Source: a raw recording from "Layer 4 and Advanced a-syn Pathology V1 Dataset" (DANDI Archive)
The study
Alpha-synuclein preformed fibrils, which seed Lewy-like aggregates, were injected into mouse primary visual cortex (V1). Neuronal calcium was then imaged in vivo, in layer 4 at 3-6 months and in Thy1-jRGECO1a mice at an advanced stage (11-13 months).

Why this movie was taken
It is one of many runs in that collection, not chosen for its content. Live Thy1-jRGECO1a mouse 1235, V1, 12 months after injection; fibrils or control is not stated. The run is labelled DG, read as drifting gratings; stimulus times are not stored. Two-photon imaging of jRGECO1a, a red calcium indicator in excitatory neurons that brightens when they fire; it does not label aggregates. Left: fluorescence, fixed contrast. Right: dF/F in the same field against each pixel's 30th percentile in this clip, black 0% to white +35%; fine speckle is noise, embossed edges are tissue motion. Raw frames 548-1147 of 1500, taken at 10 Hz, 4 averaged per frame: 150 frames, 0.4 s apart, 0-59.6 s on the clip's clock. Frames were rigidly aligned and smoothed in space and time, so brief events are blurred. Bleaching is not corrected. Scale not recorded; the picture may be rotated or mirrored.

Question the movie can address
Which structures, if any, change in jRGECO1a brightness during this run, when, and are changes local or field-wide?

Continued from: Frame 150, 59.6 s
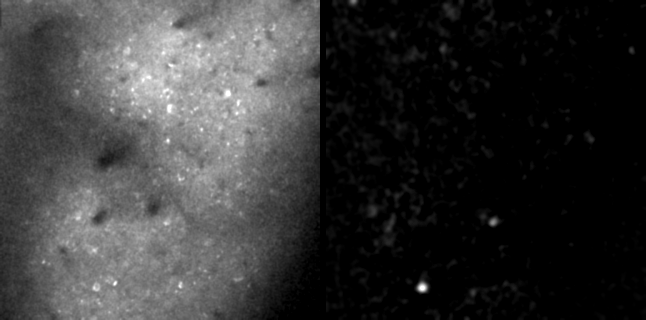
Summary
In this V1 field, jRGECO1a brightens when spiking lets calcium into excitatory neurons, while diffuse neuropil signal pools their many dendrites and axons, so it probably reports shared input. The field alternated between neuropil rises, some regional, and sparse transients in compact structures, many probably cell bodies. A burst in the first group's half was under way at the start and peaked at 0.4 s; the second's followed at 4.0 s and rose again at 15.2 s. Individual cells then dominated: one beyond the round somata at 24.8 s and again at 50.0 s, and about five scattered structures at 31.2 s. One of those five, beside the somata, kept recurring, with peaks at 32.0, 35.6, 40.0 and 43.6 s. Activity moved to second-group structures at 40.4 and 48.4 s, back to the somata's neighbourhood at 50.8 s, and ended in a second-group cell at 59.6 s. Active cells usually dimmed over about 1-2 s or more; this sensor halves within about 0.2 s in Thy1-jRGECO1a mice (PMC6181368), so longer declines suggest dwindling spiking. Repeated field-wide lows, including 6.4, 14.0, 38.4 and 55.6 s, are shallow, 5-10% under baseline, and landmarks stay sharp. They look more like pauses between shared rises than loss of focus, though uniform dimming is not excluded.

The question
The movie answers this partly. Compact structures clearly change locally: at 31.2 s five stand out from weak neuropil, including a round profile prominent in raw fluorescence, and at 59.6 s two stand out in a nearly dark field. Regional neuropil changes are also visible, at 0.4-0.8, 4.0 and 15.2 s. Field-wide changes occur too and are the commonest: the two halves usually rise and fall together. Lows such as 14.0 and 38.4 s cannot be cleanly assigned to neurons, because dimming of the whole picture would look alike. Slow focus drift is possible at about 25-29 s, and a small sideways step occurs near 31 s and back near 49 s. The movie cannot show whether gratings drove any event, or whether aggregates affected it.

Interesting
1. Neuropil recurs about every 4.0 s (autocorrelation 0.36). Grating runs from two other mice show the same interval (0.33 and 0.36), another run from this mouse shows it weakly (0.13), and this mouse's spontaneous run does not (0.0). A stimulus cycle is the likeliest cause, above a spontaneous rhythm. Moderate confidence: each clip lasts only a minute, and stimulus-locked movement could also recur. Test: align all raw frames to stimulus, pupil and running records.

2. Many of the brightest resting puncta changed little, whereas the strong responder at 31.2 s was inconspicuous beforehand. The puncta may hold lysosomal sensor, as reported in this mouse line (PMC6181368), or age-related autofluorescence rather than active cytoplasm. Moderate confidence. Test: spectral imaging, then lysosome and phosphorylated alpha-synuclein staining of the same field, in fibril and control mice.

3. Two neurons near the somata fired together at 31-32 s and then diverged: one recurred about every 4 s until 43.6 s, while the other stayed quiet until about 50 s. This could reflect different orientation preferences. Moderate confidence that they are separate cells, low for tuning, because the recurrent cell was active only while the field was slightly displaced. Test: align motion-corrected traces to grating direction over repeated trials, with volumetric imaging to exclude focus shifts.

